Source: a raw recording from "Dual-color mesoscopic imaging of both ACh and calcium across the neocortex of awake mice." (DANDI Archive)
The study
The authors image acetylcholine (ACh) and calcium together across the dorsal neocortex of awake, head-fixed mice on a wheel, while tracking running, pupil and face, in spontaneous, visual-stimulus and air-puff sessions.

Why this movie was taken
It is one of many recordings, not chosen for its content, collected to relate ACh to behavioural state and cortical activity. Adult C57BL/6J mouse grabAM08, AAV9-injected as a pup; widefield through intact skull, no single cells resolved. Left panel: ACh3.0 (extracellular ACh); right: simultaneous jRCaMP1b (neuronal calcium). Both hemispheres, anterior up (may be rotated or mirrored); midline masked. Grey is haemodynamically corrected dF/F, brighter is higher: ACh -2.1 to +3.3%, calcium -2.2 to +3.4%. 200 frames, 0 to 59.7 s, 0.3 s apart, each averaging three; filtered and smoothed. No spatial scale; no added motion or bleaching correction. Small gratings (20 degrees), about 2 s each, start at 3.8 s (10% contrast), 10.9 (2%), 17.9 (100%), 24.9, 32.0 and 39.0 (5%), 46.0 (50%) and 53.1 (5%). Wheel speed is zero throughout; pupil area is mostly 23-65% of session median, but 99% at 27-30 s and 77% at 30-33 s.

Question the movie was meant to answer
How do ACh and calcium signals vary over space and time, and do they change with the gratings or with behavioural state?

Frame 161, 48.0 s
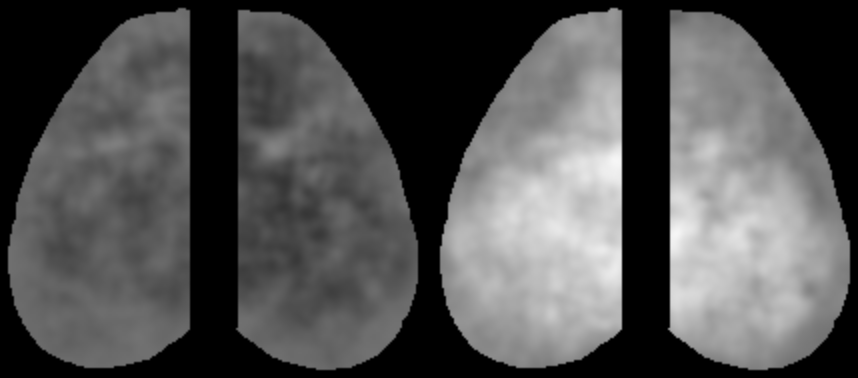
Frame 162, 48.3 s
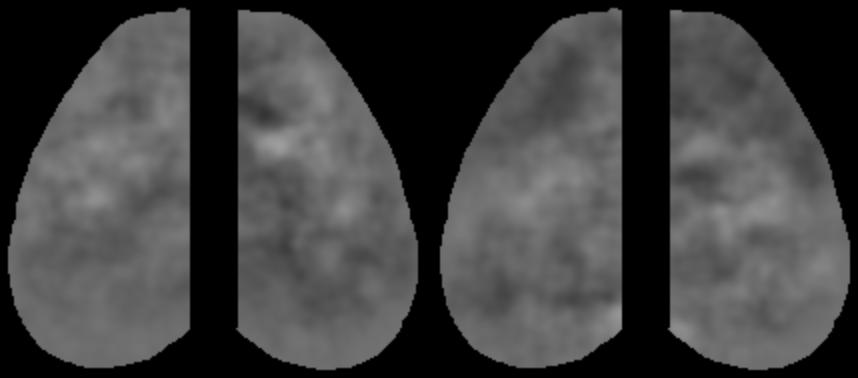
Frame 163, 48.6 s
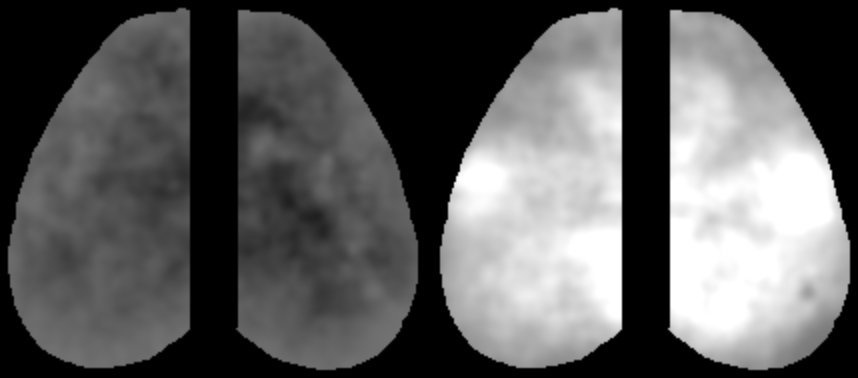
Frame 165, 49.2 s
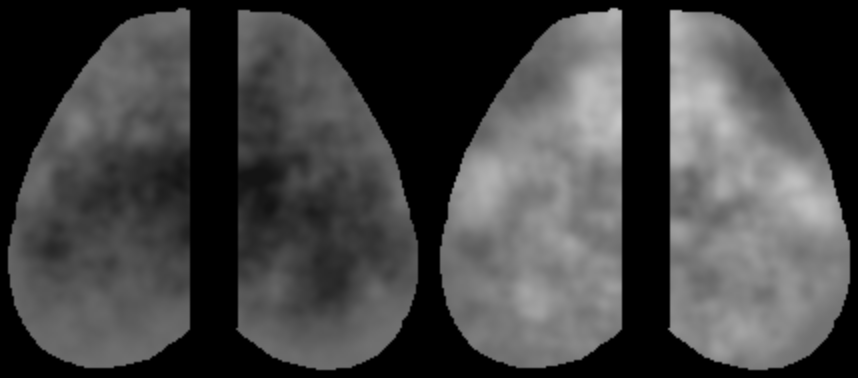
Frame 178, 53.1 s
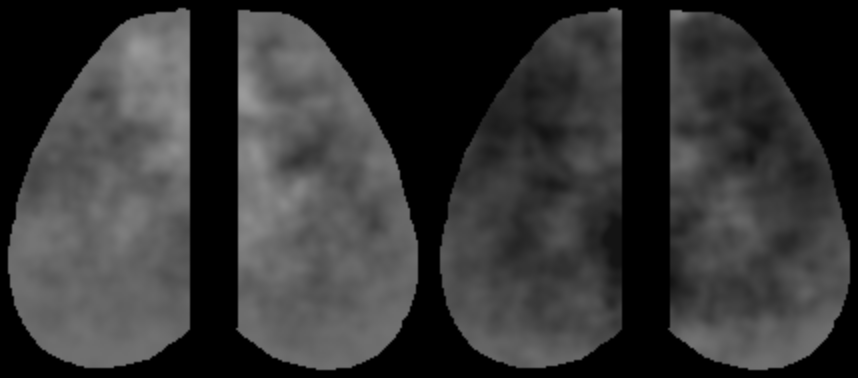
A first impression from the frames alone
Cortex appears to switch at about 52-53 s from a calcium-burst, low-ACh mode to an ACh-pulse, quiet-calcium mode, and the fast coupling changes sign. At 48.0-51.6 s calcium bursts are the largest of the movie while ACh is low and steps the opposite way. From 54.0 s ACh fires the largest pulses of the movie (54.0, 56.7, 58.2 s), calcium is mostly quiet, and the jumps into 54.0, 56.7 and 58.2 s go up in both signals. A fixed crosstalk or a fixed correction error would normally keep one sign, so the reversal hints at two network modes. The pupil stays small and the wheel still, so the switch would be hidden from the usual state measures.

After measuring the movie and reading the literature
Calcium bursts give way to acetylcholine pulses
In one motionless mouse with a very small pupil, large cortical calcium bursts during low acetylcholine gave way within seconds to strong acetylcholine pulses, possibly a brief rise from drowsiness, and the apparent reversal in how the two signals move together comes mostly from three pulse onsets.

Tests that would decide the matter, EEG, face motion, and the reference channel, were not available, and one that could be run came out against my account: in this clip only 4 of 8 large acetylcholine rises are followed by a wider pupil, which is the base rate.

What is seen: from 48 to 52 s posterior and medial cortex produces the largest calcium bursts of the minute while acetylcholine is near its lowest. From 54 s acetylcholine rises in three pulses and calcium between them is quiet. Both hemispheres show it.

The claim that fast coupling reverses because the network changes mode is not supported. Frame-step correlation goes from -0.63 to +0.76 and the swing beats shifted surrogates. But the negative arm is within chance (p=0.24 and 0.17), acetylcholine falls at only 5 of 12 large low-acetylcholine bursts, and 77% of the positive covariance is three frames. Without acetylcholine rises of 0.6% or more the swing is ordinary (p=0.61). Coupling also wanders several times earlier in the minute.

A simpler rule is enough: large acetylcholine rises carry a calcium rise, in 49 of 55 events over 6 of 6 movies. Stretches with pulses therefore look positively coupled. A small constant negative leak would fit too; its slope before the change, -0.065, lies inside the wide interval after it.

For the levels I favour an arousal change, at about 60%. Pupil is smallest during the bursts (23-27%) and 38-43% afterwards, so the usual measure was not blind. The same mouse's air-puff session has a similar sequence with pupil going 48-135-218%, though calcium does not fall quiet at once there. That is 2 of 6 clips and 1 of 3 mice. Against it, pupil reached 99% at 27-30 s while acetylcholine stayed low, pupil-acetylcholine correlation here is weak (0.33) and negative in one other movie (-0.47), and the link between low acetylcholine and large calcium steps fails in the other five movies. Drowsiness is inferred.

Processing matters. Averaging three frames merges events under 0.3 s, so real order within a pulse onset is lost and shared steps can look simultaneous; haemodynamic correction could leave the small negative slope; clipping understates the bursts; and a 60-s excerpt cannot show whether states recur. None would create the large level change, but the excerpt and averaging could create much of the apparent coupling reversal.

The nearest paper opened, Reimer 2016, already links small pupils to low-frequency activity and cholinergic axons to pupil. What is left is one two-signal example. The source paper could not be opened.

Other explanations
1. Two discrete network modes with opposite fast coupling: ~10%. For: split slope BIC gain and surrogate-significant swing. Against: chosen post hoc, carried by three frames, negative arm within chance, swing ordinary without pulse onsets.

2. Fixed small negative contamination (haemodynamic residual or crosstalk) plus real pulses: ~30% that it adds to the negative arm. For: slope outside pulses -0.065 (CI -0.109 to -0.012) before; the later CI (-0.17 to 0.44) includes it. So a sign reversal does not exclude a fixed error. Against: burst ACh map does not match the calcium map (r=0.03); in the air-puff clip 10 of 11 large calcium rises have non-falling ACh. Needed test, raw and 395 nm channels or a mutant sensor: not available.

3. Gratings: ~15% for the 54.0 s pulse only (0.9 s after a 5% grating). ACh rises after 5 of 8 gratings (-0.78 to +1.39), no consistent response. The pulses at 56.7 and 58.2 s come after offset.

4. Bleaching, drift, display scaling: <5%. Change is abrupt, regional and reversible.

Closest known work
Nearest, opened: PMC5105162, Reimer 2016. Cholinergic axon activity in cortex tracks pupil in quiet waking; its introduction says low-frequency cortical activity grows with pupil constriction, especially below a critical size. Same: small-pupil synchrony and pupil-linked cholinergic activity. Differs: axon calcium, no ACh sensor with simultaneous calcium map. Left as new: only an example seen with both signals across dorsal cortex, in one mouse.

PMC10238096 (opened): common arousal signal in cholinergic axons over dorsal cortex; no paired cortical calcium coupling.
PMC5289927 (opened): ACh low in NREM; biosensors in prefrontal cortex and hippocampus.
PMC7758068 (opened): head-fixed mice often fall asleep with eyes open, large blood-volume changes; no ACh.
PMC13251989 (passages opened): ACh photometry tracks spontaneous pupil and face changes; no calcium.
PMC10661869: source paper, not openable.

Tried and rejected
- Split versus ACh-level slope: split wins on BIC but through three pulse frames; level term useless before 52.7 s.
- Spatial coupling within frames: weakly positive in 7 of 7 segments (0.05-0.24), no reversal.
- Event-triggered averages: bursts almost no ACh deflection; pulses carry a calcium rise at onset.
- Lagged cross-correlation: inconclusive, calcium alternates frame to frame.
- Grating-triggered ACh: inconsistent.
- Pupil rise per ACh pulse: 4 of 8 in main, 5 of 9 in air-puff clip, about base rate in 3-s bins.
- Calcium step size versus ACh level as a general rule: fails in 5 of 5 other movies.
- Not run: raw and 395 nm channels, mutant sensor, face motion, whole sessions (unavailable); formal two-state model.

